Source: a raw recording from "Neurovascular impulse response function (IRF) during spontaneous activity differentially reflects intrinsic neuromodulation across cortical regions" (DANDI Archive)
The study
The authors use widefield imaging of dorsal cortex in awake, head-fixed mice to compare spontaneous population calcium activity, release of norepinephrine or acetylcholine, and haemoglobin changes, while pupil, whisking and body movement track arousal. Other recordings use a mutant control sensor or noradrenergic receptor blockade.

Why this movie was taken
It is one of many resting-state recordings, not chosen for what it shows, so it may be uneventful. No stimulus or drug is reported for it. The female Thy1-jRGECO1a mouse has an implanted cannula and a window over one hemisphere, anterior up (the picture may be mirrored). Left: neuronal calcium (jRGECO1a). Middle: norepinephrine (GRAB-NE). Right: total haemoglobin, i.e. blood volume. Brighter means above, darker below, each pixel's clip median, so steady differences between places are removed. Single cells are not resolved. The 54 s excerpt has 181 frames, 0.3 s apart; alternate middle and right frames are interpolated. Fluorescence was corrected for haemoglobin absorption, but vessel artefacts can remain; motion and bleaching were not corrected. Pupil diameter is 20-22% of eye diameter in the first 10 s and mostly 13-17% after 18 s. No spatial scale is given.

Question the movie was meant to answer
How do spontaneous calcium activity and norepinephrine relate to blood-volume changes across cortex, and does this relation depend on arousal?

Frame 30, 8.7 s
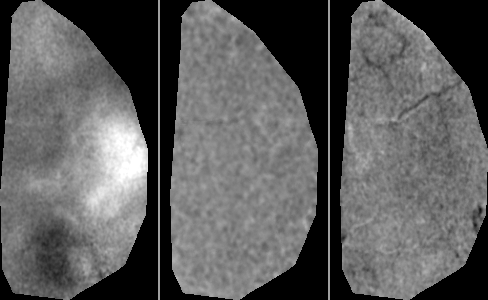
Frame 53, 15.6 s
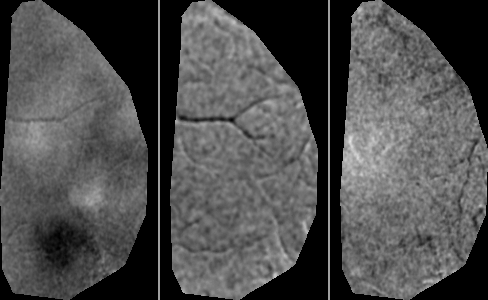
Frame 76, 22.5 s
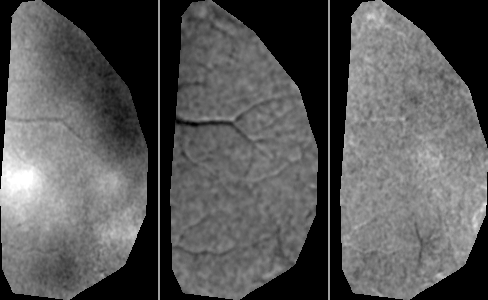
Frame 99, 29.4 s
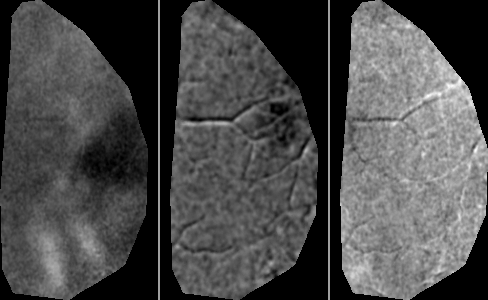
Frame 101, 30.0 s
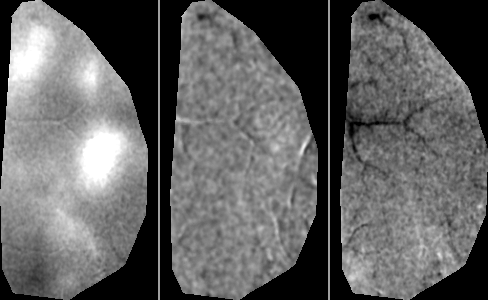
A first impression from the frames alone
Recurring, sharply bounded silence confined to one posterior area. Seen: a compact patch at nearly the same place goes dark in calcium at 10.8, 15.6, 19.8, 24.6, 26.1, 45.0, 51.9 and 54.0 s. Its edge is abrupt, especially at 24.6 and 26.1 s, and adjacent cortex stays active. Some silences last about 2 s, longer than most lateral ones. None this deep is shown in the first 8 s, when posterior cortex is mostly active; the first appears at 8.7 s, before most of the pupil decrease. Blood volume also falls locally at 25.8-26.4 s, arguing against a pure calcium-channel artefact. Inference: a whole visual area may enter a local off-like state while the mouse is awake, possibly more often as arousal falls. Blinking, eye movement or changed illumination could also withdraw its drive.

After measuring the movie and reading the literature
Visual cortex dips: probably ordinary activity troughs
A patch at the back of one mouse's cortex, probably the primary visual area, really does dim again and again while nearby cortex stays active, and it is probably the low half of ordinary ups and downs, although this movie cannot rule out a separate brief 'off' state.

Said first: whether these dips are a separate 'off' state cannot be decided here. Spikes, absolute baseline, retinotopy and eye events are missing, and two tests I first relied on failed their own controls. Planted off-spells were detected in 0-5% of trials by the surrogate test and left skew near zero.

Seen: a compact posterior patch loses calcium signal at 8 of 8 listed times (-2.3 to -3.7%), and by a strict local rule in 10 events, with 9 mirror-image bright events. It has more frames below -2% than the five other discs in this clip. Its position suggests primary visual cortex, which is inferred.

Details to correct: the patch is already at -3.1% at 6.9 s; the longest unbroken run below -1.5% is about 1.2 s; the edge is about 27 px wide, like that of bright events, and looks sharper because up to 98% of the patch is at the black limit.

Repeats: strict events occur in all 4 other calcium movies but are frequent in only one, from the same mouse (11 events; others 0-3 per hemisphere). In both other recordings of this mouse the lateral disc has more local dips, so the claim stays with this clip and mouse.

The slow dips are neural. Slow local calcium predicts blood volume 0.9 s later (r = 0.69 here, 0.77 in rec_16137804), and blood volume was low after 6 of 6 slow troughs. Coupling was not significant under blockade and trough responses were inconsistent in rec_16137899. A haemoglobin residual exists in the mutant sensor but is a tenth of the calcium signal. The same coupling in lateral cortex makes the fall at 25.8 s expected.

Ordinary or special? Shared footprint with bright events and a preferred one-state fit lean towards ordinary troughs, weakly. Pupil shows no relation in two movies.

Processing could shape this: median subtraction removes any absolute floor, clipping hides depth, taking every third frame can fold a 3-5 Hz rhythm into slow flicker, and a 54 s excerpt may catch an unusual stretch. It would not create the local blood-volume fall.

Nearest paper opened: PMC6510533, ongoing fluctuations local to single areas. What is left is a description from one mouse. The source paper could not be opened; its abstract is silent on this.

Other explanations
1. Discrete local off-like state, about 15%. For: local, recurrent, with a real blood-volume fall. Against, weakly: one-state fit preferred. An arousal link is not supported: Spearman of 2-s dark fraction with pupil -0.23, p 0.25 here and 0.01, p 0.96 in rec_16137804. That is a null from 27 bins in each of two movies, over a narrow pupil range here, so a weak link is not excluded.
2. Undersampled 3-5 Hz visual rhythm. Meaningful contribution to the fast flicker about 20% (can coexist with any of the others); whole cause under 5%. V1 and medial-posterior discs have coherence 0.65 at 0.67 Hz, null 0.35, as a 2.7 or 4 Hz rhythm sampled at 3.3 Hz could give; so could a true 0.67 Hz signal. Other frequencies are also above null.
3. Blink, eye movement or light change, about 8%. No eye-event record; untested.
4. Haemoglobin or motion artefact as main cause, about 3%. A residual exists: in the mutant movie the local sensor signal follows local blood volume at r = 0.69-0.76, but its SD is 0.15% against 1.46% for local calcium here. The sensor channel here also dips with calcium (local difference -0.16% dark minus bright; r 0.46 at +0.6 s, 0.34 after removing blood volume). My draft said there was no match in that channel; that was wrong. It is about a tenth of the size needed. Calibration: the mutant movie is another mouse and wavelength.

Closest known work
Nearest: PMC6510533 (passages read): widefield calcium and voltage in awake mice; ongoing fluctuations local to individual areas, visual areas included, larger than visual responses. Same: area-confined ongoing activity. Differs: task and bilateral focus; low phases not singled out. Left as new: only a description of how often and how deep such dips are in one mouse.
PMC5648115 (passages read): Thy1-GCaMP6 with haemodynamics, awake and anaesthetised; area networks including visual. Differs: correlation maps, not single troughs.
PMC12894671 (passages read): spontaneous 5 Hz bouts in V1 with retrosplenial cortex, median 0.54 s. Differs: voltage, faster; not testable at 3.3 Hz.
PMC4686423 (passages read): local OFF periods, mean 122 ms. Differs: induced through the thalamic reticular nucleus, with spikes recorded, much briefer.
PMC5883328 (passages read): arousal effects depend on sensory modality; background.
PMC12632314 (abstract only): induced ON/OFF periods in awake mice.
PMC5444194 and PMC8815448: 3-5 Hz / alpha papers cited; could not be opened.

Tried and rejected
Surrogate test of dip length and sustained depth: p = 0.85 (run), 0.33 (2 s), 0.12 (3.6 s) against spectrum-matched series; p = 0.42, 0.013, 0.002 against plain shuffles. Withdrawn as evidence: planted spells detected in 0-5%. Symmetry test: withdrawn, no power. Whisking and accelerometer against dips: none significant. Few dark frames in the opening 8.1 s (1 of 27): 6.5% of overlapping windows have as few, probably one stretch; no arousal claim.
Measurements against my reading: blood-volume change averaged over the 23 deepest frames is small, at most -0.12 uM; coupling in rec_16137812 is not significant (r 0.33, p 0.07), though blood volume was below the mean after 6 of 6 of its troughs; in rec_16137899 only 2 of 6 and 3 of 6 troughs were followed by below-mean blood volume; plain shuffles are exceeded; a sensor-channel match exists; other areas dip more in two recordings. First blood-volume analysis failed on a panel-width error, redone in a check.

